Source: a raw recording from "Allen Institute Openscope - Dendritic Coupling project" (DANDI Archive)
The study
The authors image layer 2/3 or layer 5 pyramidal neurons in visual cortex of awake mice, recording a plane aimed at distal apical dendrites together with one aimed at cell bodies, to ask whether dendrite-soma coupling depends on how well visual input matches predictions.

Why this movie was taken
It is one excerpt of many recordings, not chosen for its content; here familiar movies play in their habitual forward direction, without reversal. Head-fixed male mouse 661749 (Cux2-CreERT2;Camk2a-tTA;Ai93, 85 days), primary visual cortex, free to run on a wheel. Two-photon GCaMP6f in layer 2/3 pyramidal neurons, brighter when calcium rises. Left: nominal 60 µm, aimed at apical dendrites (may include upper somata). Right: nominal 180 µm, aimed at cell bodies. Bright cells can ghost at the same spot in the other panel. Clip 0 to 50.11 s, 160 frames, about 0.31 s each (three 9.5 Hz frames averaged); motion-corrected and denoised; contrast fixed separately per panel; scale not recorded. Movies: 'Touch of Evil' 0.7-9.7 s, 'worms' 10.7-19.7, 'flower' 20.7-29.7, 'Touch of Evil' 30.7-39.8 and 40.8-49.8, with 1 s blanks between. Mean running is non-zero only between 12.5 and 30 s (7-33 cm/s per 2.5 s bin).

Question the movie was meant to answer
How does calcium activity in each plane vary over time, and does it relate to the movies, running or the other plane?

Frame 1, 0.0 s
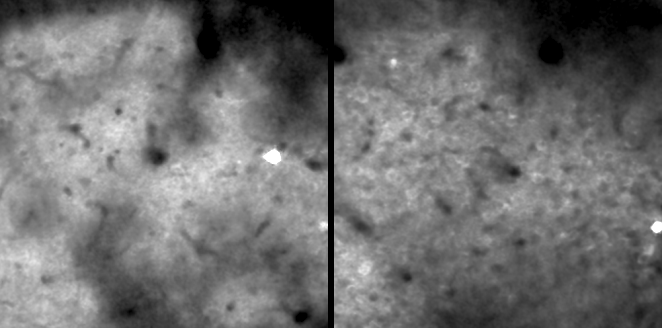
The layer 2/3 pyramidal neurons of this mouse's visual cortex are mostly quiet here, just before the first movie, with the animal standing still. These excitatory cells receive feedforward visual input mainly on basal and proximal dendrites, and much feedback on apical tufts near the surface. Spikes, and sometimes dendritic events, let calcium in, and GCaMP6f brightens within tens to hundreds of milliseconds and fades more slowly.

In the deeper plane, somata appear as faint rings because the sensor is largely excluded from the nucleus. The shallow plane is a nearly even haze of neuropil, presumably fine dendrites and axons too dense to resolve. Unlabelled blood vessels leave dark holes and streaks in both planes, and the broad shading is probably vessel shadow or uneven tissue depth.

One saturated body stands out in each plane. These could be strongly active neurons or cells with persistently high calcium or sensor level; one frame cannot distinguish them. The small spot at the shallow plane's edge matches the deep bright cell's position, so it may be a ghost rather than a dendrite.

Familiar movies will now test whether visual drive, later joined by running, recruits sparse cells or shifts the whole population, and whether the two planes change together.

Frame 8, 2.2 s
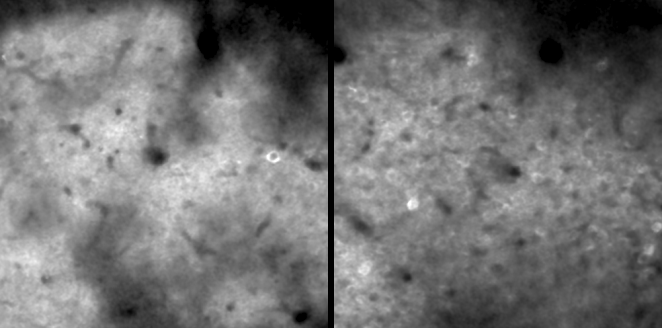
The two brightest neurons are coming down from calcium transients that began before the clip, while a different, sparse set of deeper neurons switches on after 'Touch of Evil' starts. The shallow cell drops from saturation to a ring by 1.3 s, and the deep edge cell dims through 2.2 s, as expected when spiking slows and calcium is pumped out. This argues against persistently high calcium or sensor level. The ring, with its dark nucleus, identifies the shallow cell as an upper soma. The shallow edge spot faded with the deep cell, supporting a ghost.

In the deeper plane, one soma is faint at 1.9 s and bright at 2.2 s, over a second into the movie, and a few other small groups brighten weakly. A particular image feature may have driven them, but spontaneous firing is equally possible until the movie repeats. The background of both planes, mostly neuropil, lifts by only about 2% at 2.2 s, so any population or dendritic shift accompanying this recruitment is slight and shared.

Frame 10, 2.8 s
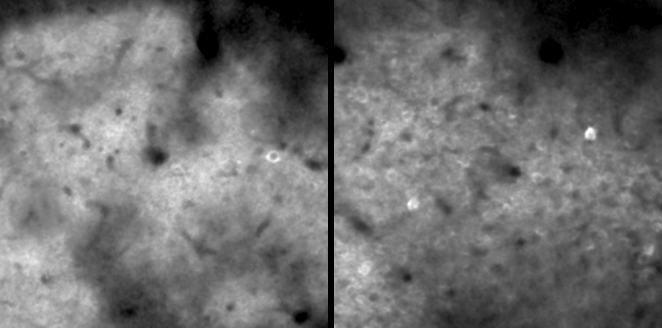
A second deep-plane neuron is now firing strongly while the one that switched on earlier begins to recover, so activity is passing between individual cells rather than rising across the population. The new soma is barely visible at 2.2 s, clear at 2.5 s and saturated by 2.8 s. Calcium that keeps climbing this long probably reflects a burst of spikes, though 0.31 s averaging and denoising could smear a briefer one.

The earlier soma stays bright through 2.5 s and then dims, and several weakly active groups and the deep edge cell fade too, consistent with spiking slowing and calcium being cleared. Neighbours of the new cell stay quiet. This staggered recruitment would fit neurons tuned to different moments of the film, but spontaneous bursts remain possible.

In the shallow plane, the neuropil holds steady and the upper soma keeps dimming slightly. A tiny spot matching the new deep cell's position is probably its ghost, so it is not evidence of dendritic coupling.

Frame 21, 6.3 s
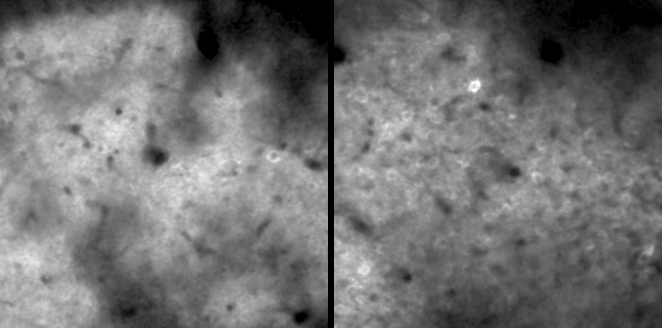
The deeper plane's neurons keep handing over, now with some overlap: as the second strong cell recovers others fire briefly, the plane falls nearly quiet, and then a third cell switches on. The second soma is still saturated at 3.5 s, is clearly dimmer by 4.1 s and is close to background by 5.0 s, as expected when a burst ends and calcium is cleared. A cell at the near edge flares strongly at 3.8 s and is gone by 4.4 s, and the cell that switched on first fires again at 4.7 s, so it is not confined to one moment of the film. The third neuron is indistinguishable at 5.7 s and bright by 6.3 s, as a ring around a dark nucleus, while its neighbours stay quiet.

This handover again fits cells tuned to different moments of the film, about 5.6 s in for the newest, and the later repeats can test that.

In the shallow plane, the spot matching the second cell grows at 3.5 s and fades with it, strengthening the ghost reading. The upper soma declines more slowly, perhaps through residual firing, and the neuropil stays close to its starting level, so no broad dendritic response is evident.

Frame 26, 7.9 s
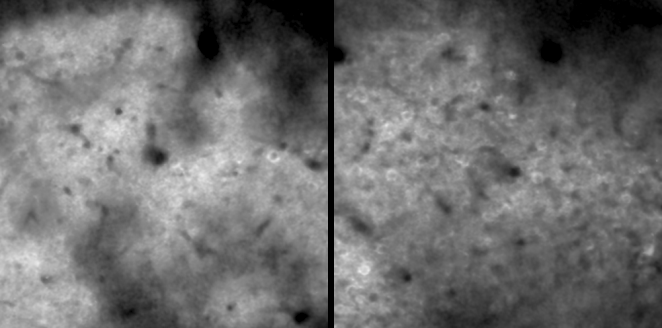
The third deep-plane neuron stops firing strongly and a fourth, near the plane's far edge, takes a short turn before the plane falls almost quiet again. The third cell is still bright at 6.6 s, a thin ring by 6.9 s and near background by 7.6 s. That recovery is faster than the second cell's, probably because its burst was shorter and less calcium had to be cleared. The fourth is barely detectable at 6.6 s, bright at 6.9 and 7.2 s, and gone by 7.9 s.

A further lateral cell brightens mainly at 7.6 s, and a small soma near the third stays weakly raised at 7.6 and 7.9 s, perhaps after a few spikes each. One deep soma holds a bright ring throughout, suggesting sustained firing or a high resting signal.

The background of both planes rises together by about 3% at 6.6 to 6.9 s and is back by 7.6 s. Brief weak activity spread through neuropil could do this, although signal shared between the planes means it cannot be credited to apical dendrites alone. In the shallow plane, the upper soma has levelled off as a ring and no process lights up.

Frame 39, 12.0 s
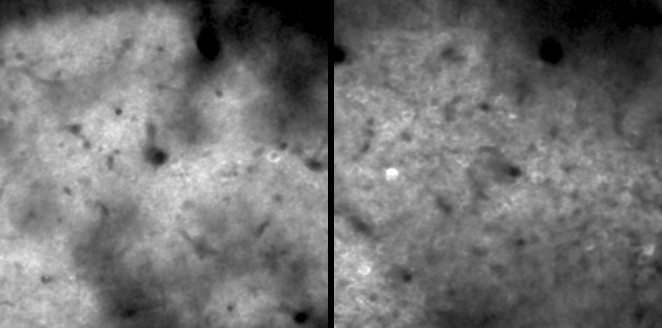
The deep-plane neurons stay sparse across the change of movie: a few cells fire late in 'Touch of Evil', the plane is nearly quiet through the blank, and another cell switches on soon after 'worms' begins. The first, in the same region as the persistently bright ring, is slightly raised at 8.5 s, saturates at 8.8 s with an edge neighbour, and is back near background by 10.1 s, so its burst was probably brief.

The 'worms' cell is a steady, faint ring until 10.7 s, then saturated at 11.3 and 12.0 s, even over its dark nucleus. That suggests strong firing, with glow from the surrounding cytoplasm masking the nucleus. Its timing fits a response to the new movie's onset or opening images, but one occurrence cannot exclude coincidence. Running has not begun, so it cannot explain this rise. Neighbours stay quiet, so the new movie does not recruit the visible population broadly.

In the shallow plane, a soma beside the large vessel brightens weakly at 9.5 s, just before the film ends, with no bright deep match, so it is probably a second upper neuron. The long-visible upper soma remains a ring and the neuropil is near its resting level, so no broad dendritic response is evident.

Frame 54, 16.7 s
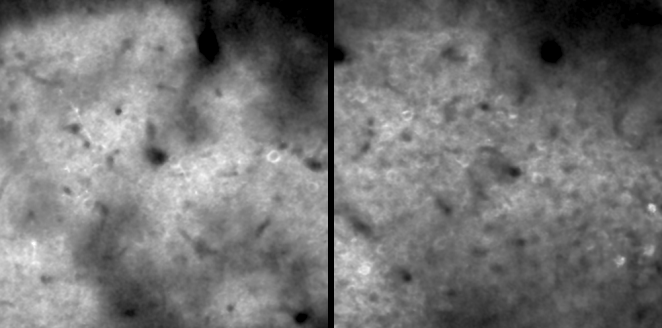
Thin neuronal processes in the shallow plane now light up, the first dendrite-like calcium signal there. Tiny spots appear by 15.8 s, and by 16.7 s several fine streaks and dots stand out from the haze on the side away from the upper soma. They are probably apical tuft branches, filled by back-propagating spikes or local dendritic events, though axons are possible. Most match no bright deep cell, so ghosting is unlikely. The shallow view has been drifting slowly since well before running, so a small focal change may have helped bring them into view.

In the deeper plane, the neuron active at the onset of 'worms' is a dim ring by 12.6 s and near background by 13.6 s. Several small cells flare briefly between 13.2 and 14.2 s, and two near the lateral edge switch on by 16.7 s. Whether any owns the bright branches cannot be told.

About a second into running, the background of both planes lifts briefly, by about 3% in the shallow and 4 to 5% in the deep plane at 13.6 to 13.9 s, then settles by 15 s although running continues, and the shallow plane begins to rise again by 16.7 s. So running alone does not hold the population up, and it or the film could have triggered the dendritic signal.

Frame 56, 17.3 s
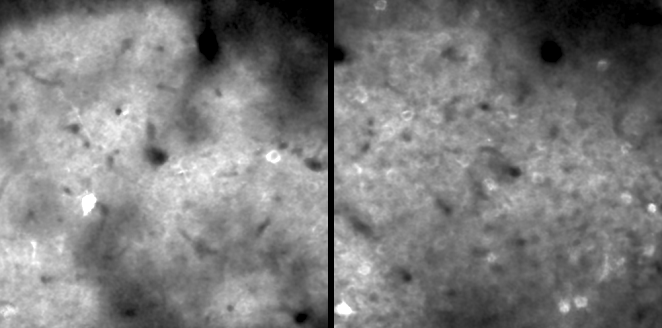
A loosely synchronous volley now recruits several neurons, breaking the earlier pattern of a few cells at a time. In the shallow plane a previously unseen soma is a ring by 17.0 s and saturated by 17.3 s, while the long-visible upper soma brightens again. By 17.3 s roughly ten deep-plane somata are newly bright or brighter, including a saturated cell at the near edge and a pair at the lower border. The lateral edge cell had already peaked at 17.0 s.

The background of both planes climbs with them, from under 3% above rest at 16.7 s to 7 to 8% at 17.3 s, so the volley rides on a broader rise that probably includes neuropil and out-of-focus cells. Shared visual drive from 'worms' or running-related input could cause this, although running began seconds earlier. Slight refocusing might reveal some of the faint rings, but vessels stay put and the saturated cells probably reflect real bursts.

The fine shallow processes weaken as the new soma climbs, so they do not simply follow its firing; a few spots beside it may be its own dendrites. A short streak also appears in the deep plane, probably a dendrite. The shallow spot matching the saturated deep edge cell is likely a ghost.

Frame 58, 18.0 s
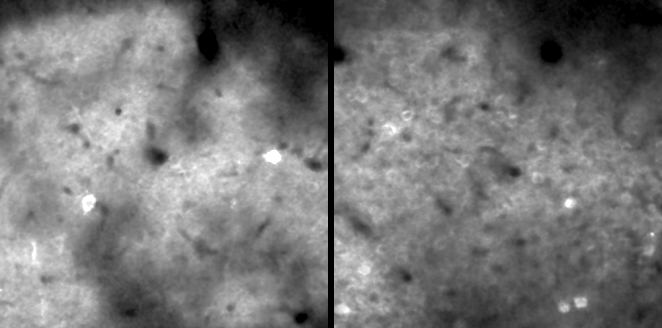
The volley is breaking up: most of the recruited neurons are recovering while a few others start firing late, so the group was only loosely synchronous. In the deeper plane, the lateral edge soma fades through 17.6 s to near background by 18.0 s, and the near-edge cell stays saturated one frame longer before dimming sharply. Several faint rings and the short dendrite-like streak also fade, while the lower pair stays bright. A central soma, indistinguishable at 17.6 s, is bright across its nucleus at 18.0 s, probably from a fresh burst, and a small group beside a dimmer ring-shaped cell also brightens. The background of both planes falls from its 7 to 8% peak at 17.6 s to about 4%, so the broad rise subsides along with the volley.

In the shallow plane, the long-visible upper soma saturates at 17.6 s as the newer soma begins to decline by 18.0 s. One vertical process stays bright and matches no bright deep cell, so it is probably a dendrite whose calcium outlasts the other fine branches.

With both 'worms' and running continuing, neither alone explains the staggering. The tiny shallow spot matching the new deep cell is probably its ghost.

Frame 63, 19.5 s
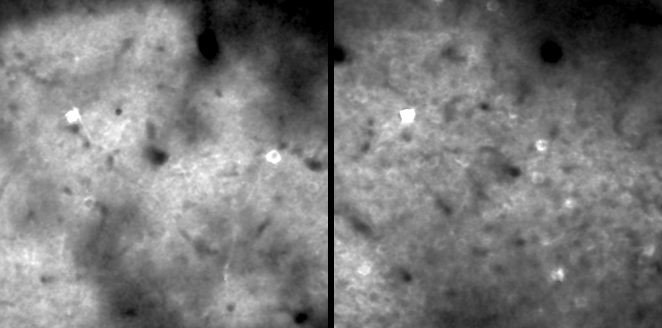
The volley has ended and the deep plane returns to staggered firing, now including a soma that had been only a dim ring. That soma brightens slightly at 18.9 s and saturates across its nucleus by 19.2 s. It is not the persistently bright ring cell, which keeps the same strength, as it has since the start, so that steady signal more likely reflects a high baseline sensor level than bursts. The central soma stays saturated through 18.9 s and nears background by 19.5 s, while the lower pair has largely faded by 18.6 s. Another soma and a small lower group rise by 19.5 s, and the background of both planes climbs again, to about 5%.

In the shallow plane, the newer soma falls to a faint ring by 18.6 s, the upper soma recovers to a bright ring, and the vertical process fades. The large bright body there at 19.2 s sits beside the bursting deep cell's position, with the small offset other ghosts show, so it is probably its ghost. A different thin process appears faintly by 19.2 s. Its brightest spot overlaps the lower deep group, but its length suggests a real dendrite.

'Worms' and running both continue, so neither can be singled out.

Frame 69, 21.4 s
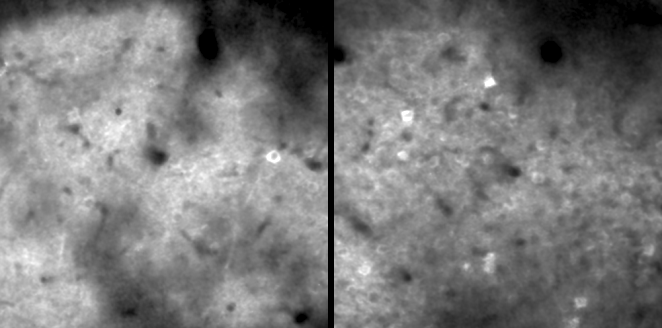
Deep-plane neurons keep handing activity from cell to cell through the blank after 'worms', so this sparse firing does not need a movie on screen. The soma and lower group active at 19.5 s recover by 20.2 s, while a small cell brightens. Two somata rise by 20.5 s, before 'flower' begins. These could be responses to the movie's end, running-related or spontaneous firing. After 'flower' starts, a lower central cell peaks at 21.1 s and another soma jumps from background to saturation by 21.4 s, possibly an onset response. The cell that burst at 19.2 s stays bright and only slowly recovers.

In the shallow plane, a thin process beside that cell's ghost stands out at 19.9 and 20.2 s, then fades; it is probably a dendrite, perhaps that cell's own. The process crossing the lower deep group's position outlasts that group, strengthening the dendrite reading. It points toward the long-visible upper soma, so may belong to it, but it holds or strengthens to 21.4 s while that soma dims. A smaller shallow soma brightens and fades without a bright deep match. The background of both planes stays 3 to 5% above rest through the blank and climbs to about 6% at 21.4 s, as 'flower' opens during running.

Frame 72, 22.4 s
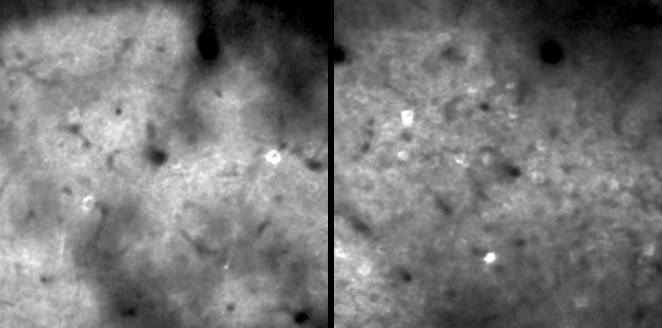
The shallow plane now shows its clearest shared peak of a soma and a process, though the link between them is weak. The long-visible upper soma climbs to near saturation by 22.1 s, and the thin process pointing toward it peaks in the same frame, still clear at 22.4 s. No bright deep cell lies beneath this process, so it may be that soma's own dendrite filled by back-propagating spikes. But it stayed nearly dark when the soma saturated at 17.6 to 18.3 s, then built up over seconds, so slow recruitment, a passing axon or a focal shift is just as possible.

A second shallow soma also fires, becoming a bright ring at 22.1 s and dimming slightly by 22.4 s without a deep match. A vertical process near it peaks at about the same time and may belong to it.

In the deeper plane, handover continues: the cell saturated at 21.4 s recovers by 22.4 s, while a compact soma in the lower central group saturates from 21.7 s. Its small ring-shaped neighbour rises and falls within three frames, but another strong cell stays saturated.

The background of both planes peaks at 7 to 7.5% at 21.7 s, about a second into 'flower', and falls to under 4% by 22.4 s. 'Flower' and running overlap, so neither cause is isolated.

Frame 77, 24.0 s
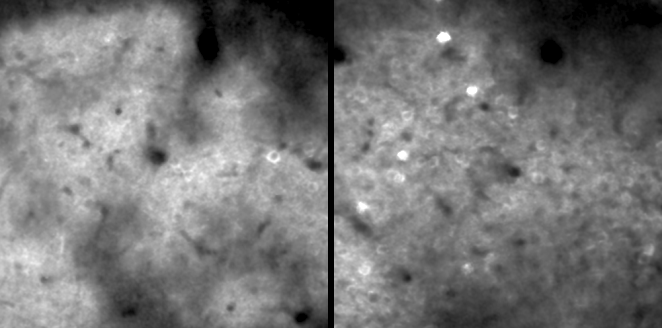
The deep plane's neurons now overlap in a staggered relay about 2 to 3 s into 'flower'. One soma saturates by 23.0 s. A second, which had faded from earlier activity, fires again by 23.3 s. A third climbs more gradually and saturates at 23.6 s, perhaps through a longer spike train. Two more brighten by 24.0 s, while the strong cells of 22.4 s recover. Shared visual drive or running-related input could raise excitability across this group, but its staggered onsets do not suggest one synchronous volley.

In the shallow plane, the upper soma dims and its candidate process fades with it, more slowly, to about 40% of its peak by 24.0 s. This parallel decline is compatible with one neuron, but the process had been rising through an earlier dip in the soma, so the pairing stays uncertain. The second soma vanishes by 22.7 s while the nearby vertical process persists through 23.6 s, weakening my suggested link between them; a focal shift could explain such abrupt loss. Another shallow body peaks briefly at 23.0 s without a deep match, whereas the later spots match saturated deep cells and are probably ghosts.

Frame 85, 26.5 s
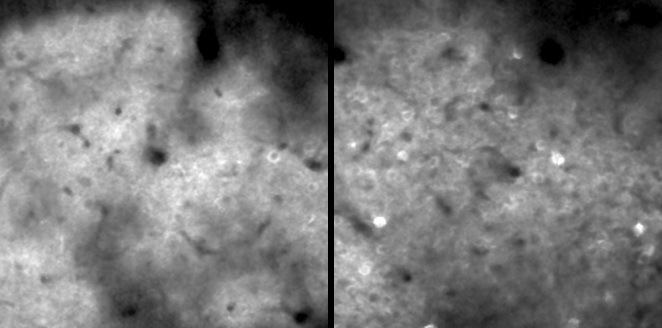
The deep-plane neurons continue their relay about 4 to 6 s into 'flower', with neighbouring cells still firing separately. By 24.3 s the two far cells of the previous volley are dimming, while a soma beside one of them and another more centrally switch from background to saturation. Both are recovering by 24.9 s. A partial ring that was already visible then saturates at 25.2 s and subsides by 26.2 s, probably a burst above weak ongoing activity. Two well-separated somata follow by 26.2 s, and another saturates at 26.5 s.

The cell that fired at 23.3 s in the previous relay fades by 25.2 s, then brightens again at 26.5 s. It is therefore not limited to one moment of the film, although a recurring feature could drive it.

In the shallow plane, the upper soma declines and its candidate process is lost by about 25.5 s. The brief spot at 25.2 s matches the saturated deep cell, so is probably its ghost; a small arc at 26.5 s lies near, but not exactly over, a bright deep cell. The background of both planes climbs from about 2.5 to 3% at 24.9 s to 5 to 6% at 26.5 s, so a modest broad rise accompanies this last group while running continues.

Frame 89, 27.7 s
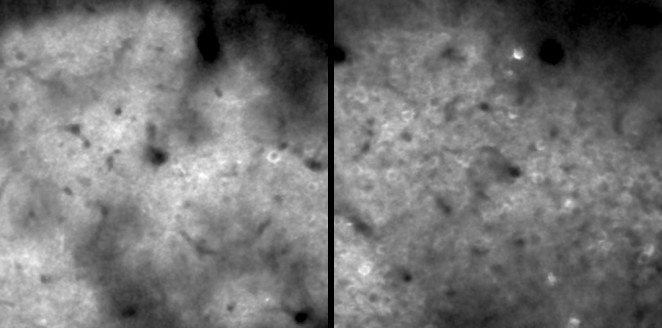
The deep-plane neurons continue their relay 6 to 7 s into 'flower', but with fewer strong cells as the last group recovers. Two of the three saturated somata dim sharply by 26.8 s, and the edge cell follows more slowly. The fast drop suggests spiking stopped abruptly, although denoising or slight refocusing could sharpen it. A more lateral soma brightens again at 27.1 s, then disappears by 27.7 s. A neuron beside the large vessel climbs to saturation and stays bright, while a lower one peaks at 27.4 s and another appears at 27.7 s. A small branched structure brightens and fades with them, perhaps a cell with its proximal dendrites.

In the shallow plane, the small arc peaks at 26.8 s while the nearby deep edge cell is dimming. Their offset and different timing make a ghost unlikely; it is probably a grazed soma or a process. Fine spots near the lower border briefly brighten, one without a bright deep match and possibly dendritic.

The background of both planes crests at about 6% at 26.8 s and falls to about 2% by 27.7 s, together with the thinning relay and slower running. The upper soma holds steady.

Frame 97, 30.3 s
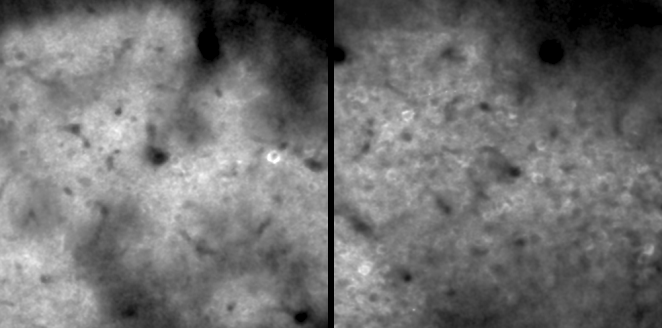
The deep-plane neurons complete one last relay at the end of 'flower', then fall almost quiet in the blank as running stops. The soma beginning to rise at 27.7 s saturates by 28.0 s; it is the central soma that also burst from 18.0 s, at about the same delay into 'worms'. Another, lower soma is faint then and saturated by 28.7 s. Both stay bright at 29.0 s, dim by 29.3 s and are near background by 29.9 s, consistent with short bursts followed by calcium clearance. Two neighbouring cells fire as they wane, one brighter at 29.0 s and the other from 29.3 s.

The background of both planes, about 2% above rest at 29 s, returns to near its resting level by 30.3 s. The earlier blank, during running, contained new transients, so the loss of running-related drive could contribute to this lull. Its overlap with the movie's end, and the plane's sparse baseline firing, prevent a firm attribution.

In the shallow plane, small spots at 28.7 s match the two saturated deep cells and are probably ghosts. The upper soma brightens at 30.3 s without a visible process, so its firing does not always light up the thin dendrite-like process seen earlier.

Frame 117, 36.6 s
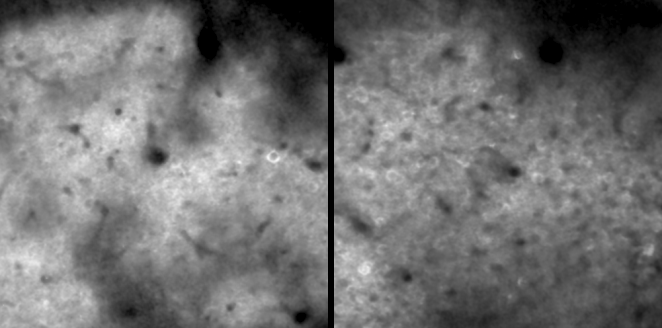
The deep-plane neurons resume sparse firing under a film logged as 'Touch of Evil', but they replay the sequence seen during 'flower'. A lower central cell at 31.2 s, about 0.5 s after onset, is the one that opened 'flower' at 21.1 s. The group at 34.4 s, including a central soma saturated across its nucleus and only faint by 35.0 s, is the group of 24.6 s, in the same order. About a dozen cells repeat at the same film time by 36.3 s. None of the strong cells of the first 'Touch of Evil' recurs: the second is flat at 33.4 s and no ring marks the third by 36.6 s.

Film-locked firing is therefore reliable here, but it does not follow the logged title. The clips may share content, or the title may be wrong. Shared timing since onset is less likely, because the first film evokes different cells.

Most repeating cells are dimmer than during 'flower', when the animal ran. Other work finds that running increases visual responses in this area (PMC5030095), but adaptation or focus could also reduce them. Running is absent, so these bursts do not require it.

In the shallow plane, the upper soma slowly dims. A small arc at 32.5 s has no bright deep match and may be a process or grazed soma; the background stays within about 2% of rest.

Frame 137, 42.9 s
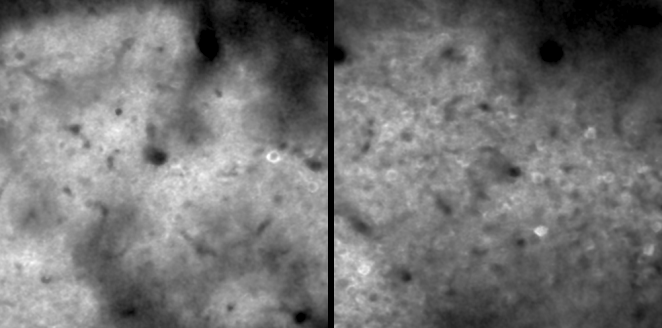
The long-visible upper soma fires a long, strong burst without running. It is a ring at 37.5 s, saturated across its nucleus at 38.8 s, larger with spiky edges at 39.7 s, and a ring again by 41.9 s. The spikes are probably the bases of its dendrites. The thin process that peaked with it at 22.1 s stays dark throughout, which weakens the idea that it is a dendrite reliably filled by this soma's spikes; a changed focus could also hide it. A short shallow streak appears only near this peak, with no bright deep match, and is probably a different dendrite. The second shallow soma rises faintly at 39.1 and 39.4 s.

In the deeper plane, the central soma that fired late in 'worms' and 'flower' brightens again at 38.4 s, at a similar delay into the film. The edge cell saturates at 39.7 s and fades by 41.9 s, its shallow spot probably a ghost. This cell and the upper soma were also lit together in the opening frame, likewise just before a film, so the pairing is not a chance event of one moment.

About 2 s into the third showing, one soma is bright and another weaker. The weaker one occupies the position of the first showing's second cell and starts within a frame of the same film time, so it is probably the same neuron. The neuropil stays within about 3% of rest.

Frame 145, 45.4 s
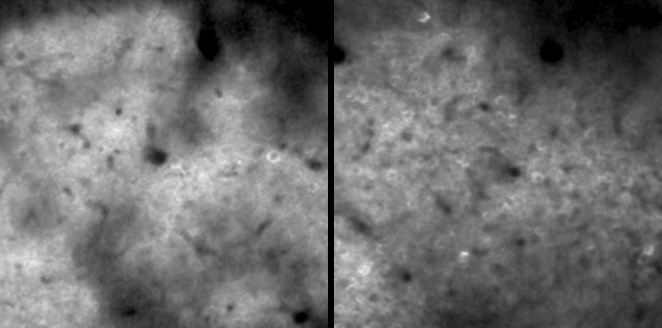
The deep-plane neurons replay part of their first-showing sequence about 2 to 5 s into the third 'Touch of Evil', while the animal stands still. The soma that was weak at 42.9 s saturates by 43.2 s, peaks at 43.5 s and falls steeply from 43.8 s to near background by 44.8 s. That course matches the first showing's second cell, at the same position, almost frame for frame. The near-edge soma flares at 43.8 s and is nearly gone by 44.4 s, also as in the first showing. These repeats make chance bursts unlikely and point to image features as the drive.

Other cells repeat less closely. The cell that was brightest at 42.9 s dips at 43.2 s, rebounds at 43.5 s and fades over the next second, so it probably fired at least two short bouts; it was much weaker in the first showing. A soma at the far border rises from 44.4 s and peaks with a lower soma at 45.1 s; both are dimming by 45.4 s.

In the shallow plane, the upper soma stays a ring and no process lights up. The background of both planes slips from about 3% above rest at 43.2 s to slightly below it at 45.4 s, so these somatic bursts bring no broad dendritic rise.

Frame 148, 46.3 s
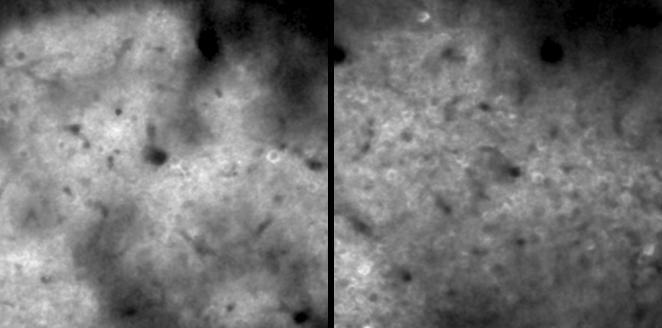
The deep-plane neurons slip into a near lull about 5 s into the third 'Touch of Evil', with one cell at the far border firing again. The lower soma falls from moderately bright at 45.4 s to nearly background by 45.7 s, so its spiking probably ended abruptly after a short burst. The far-border soma also falls by more than half between 45.4 and 45.7 s, then rebounds at 46.0 s and is still a visible ring at 46.3 s, which suggests a second short bout of spikes. The same cell had a weaker rise at about this point in the first showing, 6.0 s into the clip, so the repeat fits a film-locked response. A cell cut off by the near edge brightens only at 46.3 s and may be starting a new transient.

The third cell of the first showing switched on at about this point in the film, yet it is flat here. So some cells repeat with the film and others do not, which is expected of variable cortical responses, although its onset is only just due.

In the shallow plane, the upper soma remains a ring. The background of both planes recovers by about 2.5% from its dip at 45.4 s.

